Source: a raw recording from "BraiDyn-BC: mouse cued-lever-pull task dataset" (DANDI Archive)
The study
25 water-restricted, head-fixed mice learned over 15 sessions to pull a lever with the right forelimb after a tone for water, while the dorsal cortex was imaged. The same mice were also imaged at rest and, under anaesthesia, during sensory stimulation.

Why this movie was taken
It is one of many, an awake resting-state recording after the day 15 task, with the animal satiated: no tones or rewards, lever free to pull. Male VG1-GC#117 (VGluT1-Cre::Ai162, 216 days) has GCaMP6s in excitatory neurons, imaged through the intact skull; signals are population activity, not single cells. Left panel: blue-excited fluorescence, fixed contrast. Right panel: blue minus violet dF/F against each pixel's 25th percentile in the clip, -4.8% (black) to +32.5% (white); some blood-flow signal may remain on vessels. Olfactory bulbs top, visual cortex bottom, left hemisphere left. 199 frames, 0-59.4 s; each averages 9 raw frames (about 0.3 s), hiding faster changes. No spatial scale. Lever pulls: 2.0-2.1, 3.2-3.5, 4.9-5.1, 20.3-20.7, 28.1, 33.3-33.5, 34.7, 37.1-37.2, 41.9-42.0, 56.4-56.9, 58.2 s. Licks: 20.6, 33.4, 56.7-57.0 s. Body movement (load sensor) is highest at 2-4 s, and also raised around 4-6, 20-22, 28-30 and 56-60 s.

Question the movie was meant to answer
How does activity across the dorsal cortex vary at rest, and does it relate to spontaneous movement?

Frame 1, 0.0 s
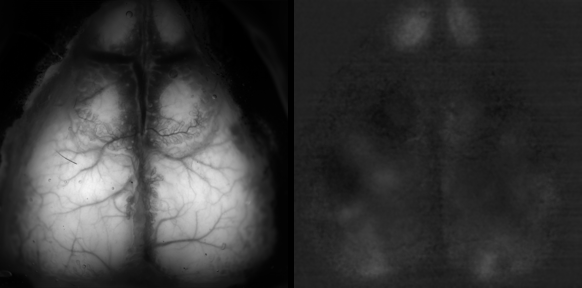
The dorsal cortex of this awake mouse starts in a quiet state, before the first lever pull and the strong body movement at 2-4 s. Its VGluT1-expressing excitatory neurons carry GCaMP6s, which brightens when spiking lets calcium in, so each patch pools the cell bodies, dendrites and axons of many neurons. The sensor decays slowly, over hundreds of milliseconds or more, and so reports bouts of activity rather than spikes. In the raw fluorescence, haemoglobin makes the branching surface vessels and midline sinus dark against the labelled tissue; the violet channel is subtracted to remove most of this blood signal.

Frontal motor areas, somatosensory cortex, midline retrosplenial cortex and posterior visual cortex are linked by thalamic, callosal and long-range cortical connections. In other mice, movement and arousal engage much of this network, even without a task. With no tones or rewards here, the recording asks whether spontaneous movements do so.

Most of the cortex now sits near its low reference level. The olfactory bulbs are modestly raised on both sides, perhaps from mitral and tufted cells driven by sniffing, which this averaging would blur. Weak patches also persist in posterior, probably visual, cortex of both hemispheres and in left parietal or somatosensory cortex, so quiet does not mean silent.

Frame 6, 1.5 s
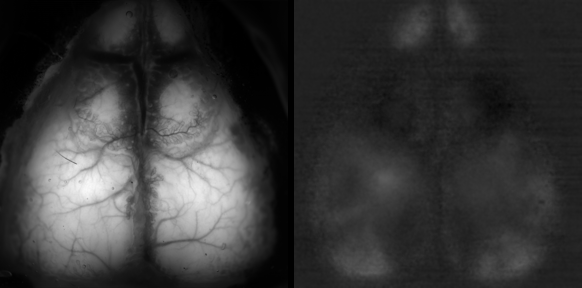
The posterior half of the cortex is starting to wake from its quiet state, about half a second before the first lever pull at 2.0 s. Lateral somatosensory cortex first dips slightly on both sides at 0.3-0.6 s. Excitatory neurons in right lateral, probably whisker-related, somatosensory cortex then brighten at 0.9-1.2 s. By 1.5 s that focus has softened into a weak rise across somatosensory and parietal cortex of both hemispheres, strongest in the persistent left medial patch, while both visual areas have also strengthened.

Frontal motor cortex does not join in: it stays near or below its reference level, dipping on the right. So this early rise is not a motor-cortex command visible at this scale. It could reflect whisker or postural feedback from small movements, rising arousal, or a spontaneous wave spreading through callosal and thalamic links; whisking was not reported, and one episode cannot separate these. The olfactory bulbs hold their modest level.

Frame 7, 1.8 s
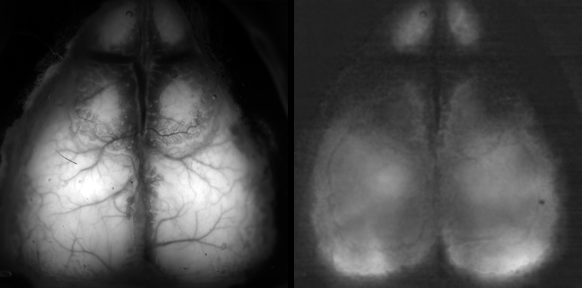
The excitatory network has switched within about 0.3 s from patchy activity to a broad, bilateral rise. Visual cortex leads at the posterior margin of both hemispheres, somatosensory and parietal cortex follow as wide fields, and the left medial patch still stands out. The olfactory bulbs strengthen too, perhaps with faster sniffing. Medial frontal cortex now rises modestly beside the midline, while more lateral frontal cortex remains weak, so frontal areas are joining late and only in part.

Such simultaneous recruitment of distant areas suggests a shared drive, probably arousal-related cholinergic and noradrenergic input along with thalamic activity, more than a wave creeping across cortex. In other mice, movement onset produces similar widespread activation, including in visual cortex. The jump is faster than typical blood-flow responses, although the vessels and sinus now stand out because they rise less than the tissue. This average may include the first pull at 2.0 s, so whether the surge precedes or accompanies it is unresolved.

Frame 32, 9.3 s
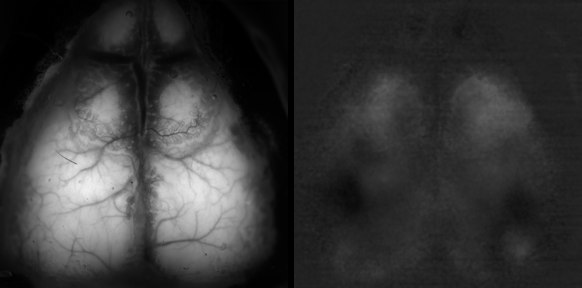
The excitatory network has gone through a whole-cortex surge and then fallen back, closely matching the movement bout. Between 3.0 and 4.2 s, with body movement strong and a pull at 3.2-3.5 s, somatosensory cortex becomes brightest on both sides, near 30%, while frontal cortex joins and reaches about 20%; the olfactory bulbs peak slightly later, at 4.5 s. Posterior medial cortex, including retrosplenial, rises less. This bilateral pattern fits whole-body feedback plus arousal better than a command for the right forelimb alone; GCaMP6s decay also helps successive bouts sum.

Frontal cortex fades first: by 5.4 s, just after the third pull, it is weak while somatosensory and visual cortex and the bulbs remain raised. As movement ends, areas dip below reference in turn: visual cortex, mainly on the right, from 6.6-6.9 s while frontal cortex briefly rebounds, then right somatosensory cortex from 7.5 s and the bulbs from 7.8 s. These dips probably reflect reduced firing after the bout, though incompletely removed blood signal could contribute.

Frontal motor areas rise again from 8.1 s and are modestly active on both sides by 9.3 s, with a small right posterior lateral focus but no recorded pull, so spontaneous activity can also occur without one.

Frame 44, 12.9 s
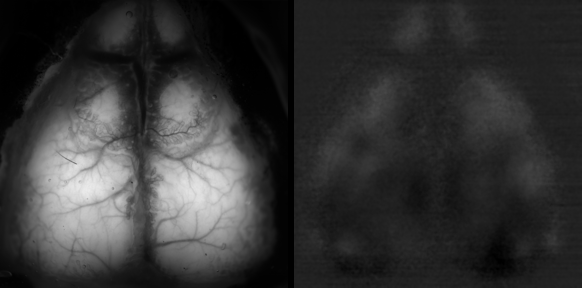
The cortex produces a sizeable spontaneous episode without a lever pull and with the load sensor still below its session average (0.8 of it at 10-12 s, against 0.2-0.4 in the calmest periods), so large-scale activity requires neither a pull nor strong body movement. Unlike the first bout, this one starts in front: bilateral frontal motor cortex strengthens from 9.3 to 10.5 s, with lateral somatosensory cortex, perhaps its whisker or face part, joining from 9.9 s. The bulbs stay quiet, as does most medial posterior cortex apart from a faint midline rise at 9.9 s, probably retrosplenial. Reciprocal frontal-sensory and callosal connections could link these active areas.

From 10.8 to 11.1 s activity shifts to broad somatosensory-parietal and lateral visual fields while frontal cortex weakens and the bulbs rise. By 11.7 s most of the cortex has collapsed, frontal areas below reference, yet the bulbs and posterior visual patches persist. The bulb signal suggests a sniff or brief arousal, perhaps with a small movement or unmeasured whisking. Firing must have dropped sharply for slow GCaMP6s to fade so fast. Visual cortex then dips, leaving weak lateral frontal and somatosensory activity at 12.9 s.

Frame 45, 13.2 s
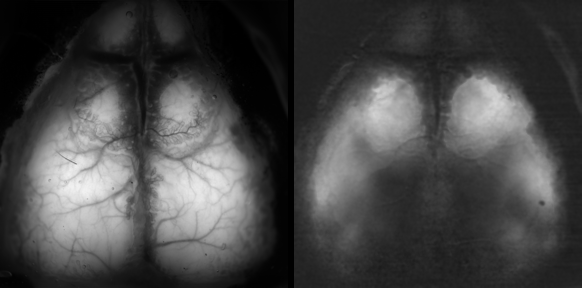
Excitatory neurons in both frontal motor areas fire in a sudden, nearly synchronous burst, with lateral somatosensory cortex, probably its face and whisker parts, joining in. The weak lateral frontal and somatosensory activity at 12.9 s becomes a strong bilateral frontal-to-lateral band within one 0.3 s step, much faster than the build-up from 9.3 to 10.5 s and too fast for a typical blood-flow response. The sharp frontal borders partly follow vessels, so they are not exact area boundaries.

Medial parietal cortex stays low, the midline, probably retrosplenial, rises only faintly, visual cortex gains just lateral patches, and the bulbs remain weak. This selectivity argues against the broad drive suggested for the first movement bout. Callosal and reciprocal frontal-sensory connections, perhaps with thalamic input, could synchronise these areas. No lever pull, lick or raised body movement accompanies the burst, so it is either internally generated or tied to an unmeasured act such as whisking or jaw movement.

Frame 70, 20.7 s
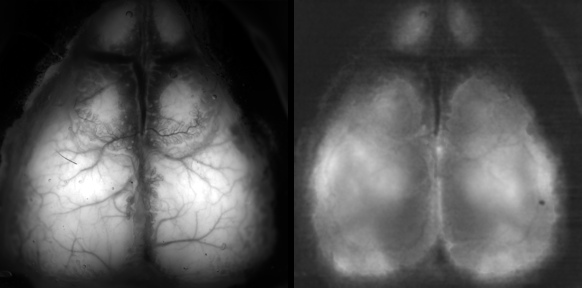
The cortex swings from the frontal-lateral burst to its opposite pattern, sinks below reference, then is recruited almost everywhere by a movement bout. At 14.4 s excitatory neurons in both visual cortices are intensely active, with weaker medial frontal and retrosplenial activity, while lateral frontal and anterior somatosensory areas are low. Medial frontal, retrosplenial and visual areas are reciprocally connected in mice, so this may be a second network taking over. No raised movement was logged; the slight image shift along the vessels follows the front-to-back balance of activity in this clip, so it need not mean that the animal moved.

By 15.6 s posterior and lateral cortex is below reference, probably as firing falls together, while frontal cortex stays near it. A weak frontal-lateral pattern returns at 16.2-16.8 s; a right-sided visual focus then persists from 17.4 to 18.6 s before near-quiet at 19.5 s.

Recruitment begins by 20.1 s, just before the 20.3-20.7 s pull, and at 20.7 s, with the pull and lick, somatosensory-parietal cortex, visual cortex and the bulbs have strengthened bilaterally. Feedback from the pull can add to this rise but did not start it. Frontal cortex rises less than in the pull-free burst at 13.2 s, again favouring arousal and whole-body movement over a forelimb command alone. The narrow bright midline may be residual sinus blood signal.

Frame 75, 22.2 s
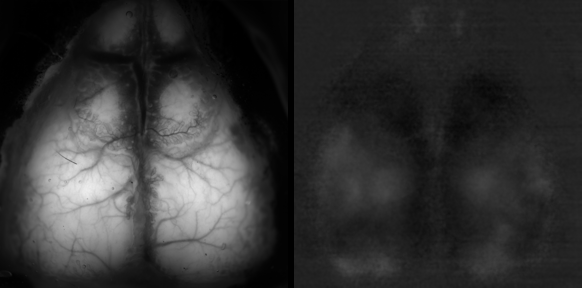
The excitatory network peaks just after the pull and lick, then shuts down from front to back within about a second. At 21.0 s somatosensory-parietal cortex is brightest on both sides and frontal cortex has strengthened too, so frontal areas are recruited more than at 20.7 s. GCaMP6s's slow rise could place this peak after the firing itself.

Frontal cortex fades first, as after the first bout, and is below reference on both sides by 22.2 s. Visual cortex and the bulbs hold until about 21.6 s, and weak somatosensory-parietal and visual patches outlast them, perhaps through lingering feedback and sensor decay. The frontal dip probably reflects firing dropping below its resting level, through inhibition or lost thalamic drive, though delayed blood-volume changes could add to it. Unlike the first bout, visual cortex does not dip early.

The bright midline and its side branches fade between 20.4 and 21.0 s with no measurable brain displacement, so a quick change of blood in the sinus and the veins feeding it, perhaps from the effort of moving, remains the likeliest cause.

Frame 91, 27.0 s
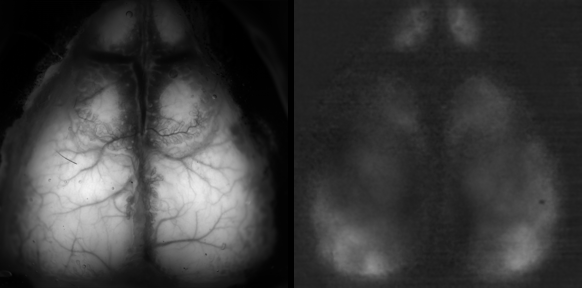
Without a pull, and with the load sensor below its session average, the excitatory network moves through a series of bilateral patterns, each lasting about a second or less. Medial somatosensory-parietal cortex rebounds at 23.1 s as the frontal dip clears, then visual cortex takes over at 23.7 s. By 24.6 s frontal cortex and paired midline strips, probably retrosplenial, are active while visual cortex and the bulbs fall.

At 25.5-26.1 s the frontal-lateral pattern of 13.2 s returns more weakly, with medial somatosensory cortex, probably its limb and trunk part, below reference. Its recurrence suggests a preferred circuit state; the low limb area would fit a still body with face or whiskers engaged, though neither was measured.

Posterior lateral and visual cortex and the bulbs brighten from 26.4 s, while the limb area is still low and frontal cortex active; by 27.0 s the limb area has recovered and frontal cortex has weakened. Visual cortex and bulbs also strengthened around the first movement onset, so this may be arousal or sniffing before the 28.1 s pull, but a similar pairing at 11.7 s led to none.

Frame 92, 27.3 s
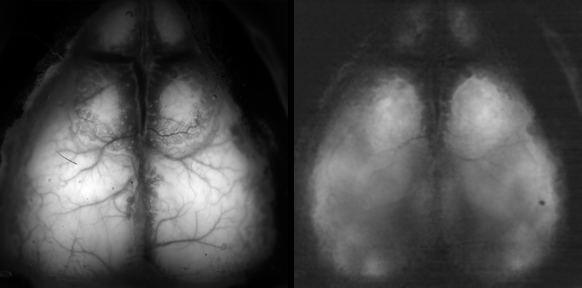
Excitatory neurons in frontal motor cortex of both hemispheres fire in a burst about 0.8 s before the 28.1 s pull, climbing from weak to the strongest signal in cortex within one 0.3 s step. Somatosensory cortex rises with them, including the medial limb and trunk part that stayed low in the pull-free burst at 13.2 s. Medial posterior cortex gains little, visual cortex keeps only weaker patches, and the bulbs fade, so the brightening at 27.0 s did not simply grow into a broad arousal surge.

Frontal cortex joined late in the first two movement bouts; here it leads. Preparation for the pull is possible, with limb cortex engaged through motor-to-sensory connections or feedback from early postural shifts. But the burst is bilateral rather than biased to the left, as a right-forelimb command might be, and similar frontal bursts led to no pull. Faint relief at tissue edges hints at slight displacement, which could not produce such a selective frontal rise.

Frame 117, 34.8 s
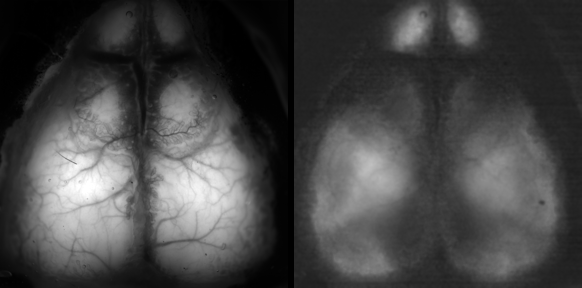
Somatosensory cortex takes over from frontal motor cortex before the 28.1 s pull. Limb and trunk cortex has already reached about 20% on both sides at 27.6 s, climbs to 27-31% by 28.2 s as frontal cortex fades, and stays intensely active at 28.5 s while the bulbs strengthen. Feedback from the logged pull therefore cannot have started it; motor-to-sensory drive or feedback from an earlier postural shift could. The near-equal hemispheres suggest whole-body movement, which was raised at 28-30 s, more than right-forelimb activity alone.

By 29.7 s frontal cortex is below reference, with a right visual focus remaining. The limb area and bulbs dip by 31.2 s, probably as firing falls. At 32.4 s most of the cortex is near reference, but paired limb or medial parietal patches, stronger on the left, are building up.

The whole network follows at 33.0 s, just before the 33.3 s pull and lick, and is strong by 33.6 s, frontal cortex included; a bright midline appears without measurable brain displacement, probably a blood change in the sinus. At 34.8 s, just after another pull, frontal cortex is weak, while somatosensory cortex, visual cortex and especially the bulbs are active. Somatosensory activity, balanced since 33.9 s, is now stronger on the left, so right-forelimb feedback is plausible despite carry-over from the earlier pull.

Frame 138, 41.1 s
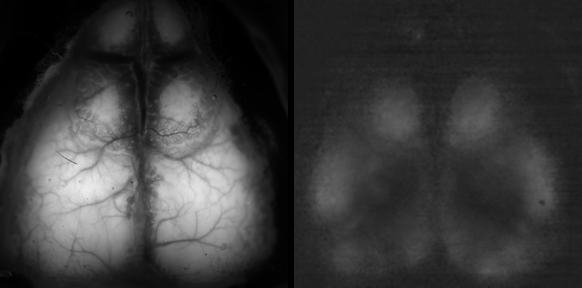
The excitatory network falls below reference almost everywhere after the paired pulls, then rebuilds in weak, shifting patterns that track lever use poorly. By 36.0 s frontal and visual cortex are well below reference, with only the limb-trunk somatosensory patches less depressed. Firing probably drops broadly, though a delayed blood-volume change could deepen the dip. At 36.3 s right lateral somatosensory cortex, perhaps its whisker part, brightens almost alone with weak right frontal activity, while visual cortex sinks further.

At 36.9 s, just before the 37.1 s pull, medial frontal cortex and the bulbs rise slightly. With the pull, at 37.2-37.5 s, the bulbs reach about 10% and much of posterior, lateral and limb cortex about 5%, limb cortex becoming stronger on the left, opposite the pulling forelimb. By 37.8 s only weak patches remain. The load sensor stayed just below its session average, so a small isolated pull may recruit little cortex.

At 39.0 s lateral frontal cortex and mainly right visual cortex are active while limb cortex and the bulbs are low. After a broader, milder rise at 40.2-40.5 s, the recurrent frontal-lateral pattern remains at 41.1 s with limb cortex low. The 41.9 s pull follows, but this pattern also occurred without pulls, so it is not specific evidence of preparation.

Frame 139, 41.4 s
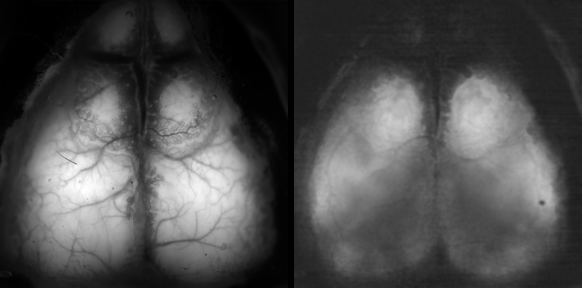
Excitatory neurons in both frontal motor areas and lateral somatosensory cortex fire in a strong, nearly synchronous burst about 0.5 s before the 41.9 s pull. The weak frontal-lateral pattern at 41.1 s was already in place, and within one 0.3 s step the same areas intensify sharply on both sides. The network therefore seems to amplify an existing state, probably through recurrent frontal-sensory and callosal excitation, perhaps with a thalamic push.

Medial limb-trunk cortex rises with them, to about 14% against about 21% in frontal cortex; visual cortex gains modestly and the bulbs stay quiet, so this is not the broad recruitment of the first movement bout. It most resembles the burst at 27.3 s before the 28.1 s pull, in which limb cortex joined to the same degree; in the pull-free burst at 13.2 s limb cortex reached only 5-6%. Preparation is therefore possible, but the bilateral pattern fits orofacial or whisker movement, or an internally generated event, too; body movement stayed below its session average.

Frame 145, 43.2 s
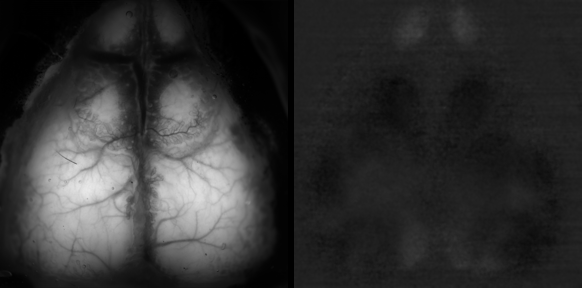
The network hands activity from frontal motor cortex to limb-trunk somatosensory cortex around the 41.9 s pull, then shuts down within about a second. By 41.7 s the frontal burst is fading while medial somatosensory cortex holds its level on both sides. At 42.0-42.3 s that area is clearly stronger on the left (about 17% against 11%, then 15% against 8%), opposite the pulling forelimb, and body movement stays below its session average. This is better evidence for right-forelimb feedback or motor-to-sensory drive than the near-symmetric response at 28.5 s, and it shows that a small isolated pull can recruit cortex clearly. A similar frontal-to-sensory shift at 11.1 s had no pull, so the order alone is not specific.

Medial frontal cortex outlasts lateral frontal cortex, which is at or below reference by 42.3 s. The bulbs peak then, perhaps with sniffing, and visual patches last to 42.9 s. By 43.2 s frontal and lateral somatosensory cortex are depressed, with only faint bulb and posterior medial activity left, probably as firing falls broadly after the burst.

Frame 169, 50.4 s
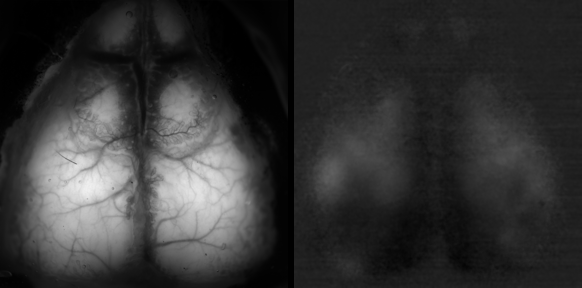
The excitatory network runs through its largest swings with no lever pull or lick. At 43.8-44.1 s nearly the whole cortex sinks about 4% below reference; the uncorrected fluorescence sinks equally, so this is probably a real fall in firing. At 44.4 s the frontal-lateral burst of 13.2 s returns on both sides while visual and medial posterior cortex, probably retrosplenial, stay depressed.

By 45.6 s this has reversed: limb-trunk cortex is depressed and posterior lateral and visual patches are active. They grow into an intense visual-posterior burst of about 30% on both sides at 46.2 s, much like 14.4 s. At 46.5 s frontal and lateral cortex join while visual cortex is still active, so over 90% of the cortex is raised. Here posterior cortex leads and frontal cortex follows, the reverse of 13-14 s, which suggests linked networks without a fixed order. Limb-trunk cortex gains least, and the load sensor stays just below its session average (0.9 at 46-48 s), so a small movement may contribute.

By 46.8 s the burst is waning and the bulbs rise, peaking at 47.4 s, perhaps with sniffing. At 48.0 s frontal and lateral cortex are depressed, while the bulbs, weak limb patches and posterior lateral foci persist. Near-quiet follows at 49.2 s, then a weak frontal-somatosensory rise at 50.4 s, brightest in left lateral cortex, with medial posterior cortex again low.

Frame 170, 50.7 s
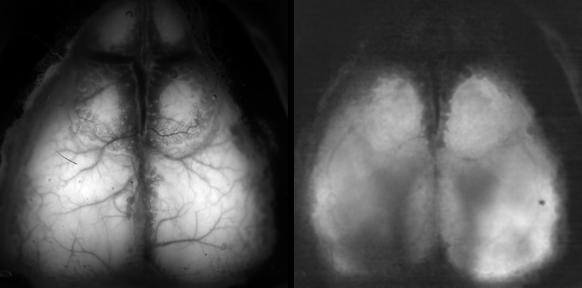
Excitatory neurons in both frontal motor areas, lateral somatosensory cortex and right posterior cortex fire in the strongest pull-free burst so far, growing within 0.3 s from the weak frontal-somatosensory rise at 50.4 s. The strongest activity is in right visual and adjoining posterior lateral cortex, which was barely active before. Its left counterpart rises mainly along the posterior lateral edge, whereas most earlier large events were nearly symmetric. Callosal links therefore do not force the hemispheres to match; in other mice, too, ongoing activity is less bilateral in part of primary visual cortex than nearer the midline (PMC6510533). Lateralised visual input or locally higher excitability on the right could explain the bias, and weaker right visual foci appeared at 17.7, 29.7 and 39.0 s.

The paired midline strips, probably retrosplenial, switch from below reference to active, limb-trunk cortex rises less than frontal cortex, left visual cortex rises least, and the bulbs stay quiet. With no recorded movement, this resembles 13.2 s with a posterior network added. As at 46.5 s, frontal-lateral and visual networks fire together, so the opposition at 13-14 s is not a strict rule.

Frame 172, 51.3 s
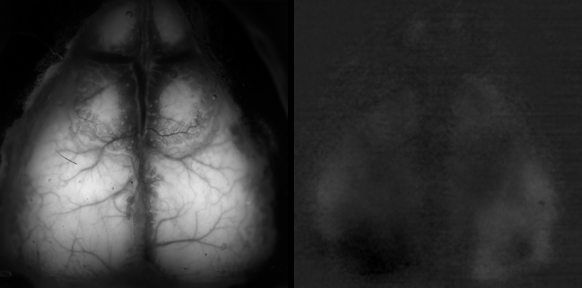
The excitatory network ends its burst almost everywhere at once, within 0.6 s, with no pull or raised movement. Frontal motor cortex, lateral somatosensory cortex and the paired midline strips fade together and are near reference by 51.3 s. Limb-trunk cortex does not take over as it did around the 28.1 and 41.9 s pulls, so a frontal burst need not be followed by sensory recruitment. Firing has probably almost stopped; the uncorrected fluorescence falls just as steeply, so blood-signal subtraction did not create the drop.

The hemispheric imbalance survives: right visual and posterior lateral cortex stays weakly active, while left visual cortex is already back at reference at 51.0 s and falls well below it. The left side had fired little, so exhaustion after its own burst is an unlikely cause; lost thalamic drive or callosally recruited inhibition is possible. The bulbs rise briefly at 51.0 s as cortex fades, perhaps with a sniff, echoing 11.7 and 42.3 s.

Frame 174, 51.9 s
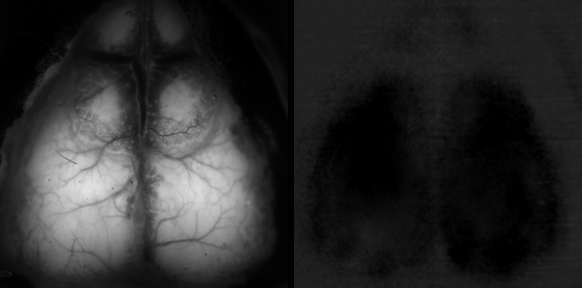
The excitatory network drops from near reference into a deep trough across both hemispheres, and the visual cortex that fired hardest falls later. By 51.6 s nearly all of cortex is below its reference level, left visual cortex most clearly, while right lateral cortex is less depressed and the bulbs are still faintly raised. By 51.9 s lateral frontal and left somatosensory cortex have sunk further, and the bulbs have slipped just below reference.

The visual imbalance has now reversed: left visual cortex is recovering towards reference as the right side dips. The two sides therefore seem to go through similar dips at different times, which fits local recovery after firing on the right, but not on the left, where little fired.

Withdrawn thalamic or recurrent excitation probably quiets the network, much as in the trough at 44.1 s. The uncorrected fluorescence falls as far as the corrected signal, and the blood signal implied by their difference changes by only about 1%, so blood volume is unlikely to be the main cause. No pull or raised movement accompanies it.

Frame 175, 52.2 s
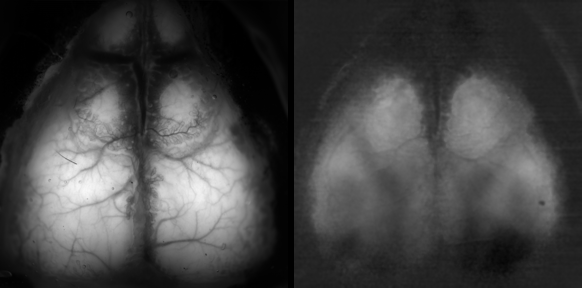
Excitatory neurons in both frontal motor areas and lateral somatosensory cortex fire nearly synchronously, lifting the network from the deep trough to strong activity within 0.3 s. Depressed cortex can evidently be re-excited quickly, perhaps by rebound from inhibition or a thalamic push spread through recurrent and callosal connections. Typical blood-volume changes would not clear this fast, so the trough at 51.9 s was probably mostly reduced firing.

The frontal-lateral pattern of 13.2 and 44.4 s thus recurs, nearly symmetric and again without a pull or raised movement. Medial limb-trunk cortex joins to about 8%, half the frontal level, the paired midline strips, probably retrosplenial, rise modestly, and the bulbs stay quiet, giving little sign of sniffing or broad arousal.

Visual cortex is left out, and the right side, which fired hardest at 50.7 s, remains clearly below reference. Lingering local fatigue there is plausible, but frontal cortex also fired strongly then and has recovered, so recovery must differ between areas, or visual cortex lacks this burst's drive.

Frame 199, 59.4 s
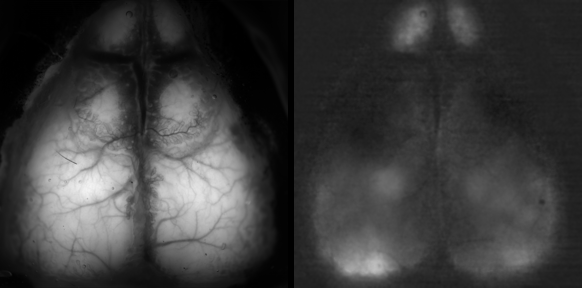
The network alternates, sinks below reference, then is recruited broadly by the final movement bout. By 53.4 s frontal and lateral cortex are deeply depressed while visual cortex is active on both sides, more on the left, so any fatigue on its right side was brief or partial. This again resembles the opposition at 13-14 s. A left visual focus persists to 54.3 s, most of cortex is below reference at 54.6 s, and near-quiet follows by 55.8 s.

Recruitment starts at 56.4 s with a long pull and raised body movement, and by 57.0 s, with licking, nearly all cortex and the bulbs are active, visual cortex most strongly. Limb-trunk cortex peaks on both sides at 57.3-57.6 s and stays high through the 58.2 s pull while the bulbs strengthen further and frontal cortex fades, favouring whole-body feedback and arousal over a right-forelimb command. By 59.4 s lateral frontal cortex has returned to reference or just below, but bulbs, left visual cortex and weak limb patches persist, perhaps through sniffing, arousal and sensor decay.

Across the clip, sustained movement bouts accompany broad recruitment, but resting cortex also generates strong frontal-lateral bursts without recorded movement.

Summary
The GCaMP6s signal pools many VGluT1 excitatory neurons, which thalamic, callosal and long-range connections bind into mostly bilateral patterns. From a patchy, quiet start (0.0 s), the first movement bout recruited visual, somatosensory and parietal cortex and the olfactory bulbs (1.8 s), then nearly all cortex by 3.0-4.2 s. Broad recruitment returned around 20.1-21.3, 33.0-34.8 and 56.4-58.2 s, with frontal cortex usually fading before posterior areas.

Between bouts, frontal motor and lateral somatosensory cortex repeatedly burst together without recorded movement (13.2, 44.4, 52.2 s), while limb-trunk cortex rose less and the bulbs stayed weak. Bursts also came before the 28.1 and 41.9 s pulls (27.3, 41.4 s); limb-trunk cortex joined them at once and took over by 27.6-27.9 s, before the first of these pulls, and at about the time of the second. Two intense visual-posterior bursts occurred without pulls (14.4, 46.2 s). Large events often ended in widespread dips (36.0, 48.0 s), and two troughs took over 90% of cortex clearly below reference (44.1, 51.9 s). These show in the uncorrected fluorescence too, so they are probably reduced firing rather than blood signal.

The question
The movie answers this partly. Resting activity clearly varies: distinct bilateral patterns replace one another within about a second (13.2 versus 14.4 s). Movement accounts for some of this, since sustained bouts accompanied broad recruitment of sensory cortex and bulbs. Some recruitment began just before the logged pull (20.1, 27.6, 33.0 s), so pull feedback did not start it; arousal, posture or preparation may have. But recorded movement is not necessary: strong bursts (13.2, 50.7, 52.2 s) came when the load sensor was near its minimum. The near-global event at 46.2-46.5 s is less clear, because the load rose to 0.9 of its session average. Pulls have no fixed signature, but after three small ones limb cortex was stronger on the left, opposite the pulling forelimb (34.8, 37.5, 42.0-42.3 s); larger bouts were near-symmetric or mixed. Few events, unmeasured whisking, slow GCaMP6s and 0.3 s averaging leave cause and timing unresolved.

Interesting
1. The frontal-lateral pattern recurs (13.2, 25.8, 41.4, 44.4, 52.2 s). Similar frontal bursts occurred in two task recordings of this mouse, about two thirds of them with a pull, and a matching pattern in another resting mouse without pulls. They could be network states or orofacial acts. Their brevity and size also call for a check against the epileptiform events of some other GCaMP6 lines, which spare visual cortex (PMC5604087); none were seen there in a VGluT1-Cre line without Ai93, and Ai162 was not among the lines listed. I am confident of the recurrence, not the cause, and alternation with visual activity has no fixed order (13.2-14.4 versus 46.2-46.5 s). Face and whisker video with electrode recordings would test this.

2. The bulbs were raised with many sensory-posterior states (34.8, 59.4 s), weak in frontal-lateral bursts (13.2, 52.2 s), and tended to peak about 0.3-0.9 s after cortex. Sniffing and arousal might accompany the late, sensory stage. I am moderately sure of the association and unsure of its cause; respiration and pupil recordings would test it.

3. Visual cortex is often lopsided: the right side led at 17.7, 29.7, 39.0 and most at 50.7 s, the left at 54.0 and 59.1 s. Local excitability or lateralised input could override callosal coupling, and others also find part of primary visual cortex less bilateral (PMC6510533). The asymmetry is clear; repeat sessions in darkness with eye tracking, plus callosal silencing, would test it.

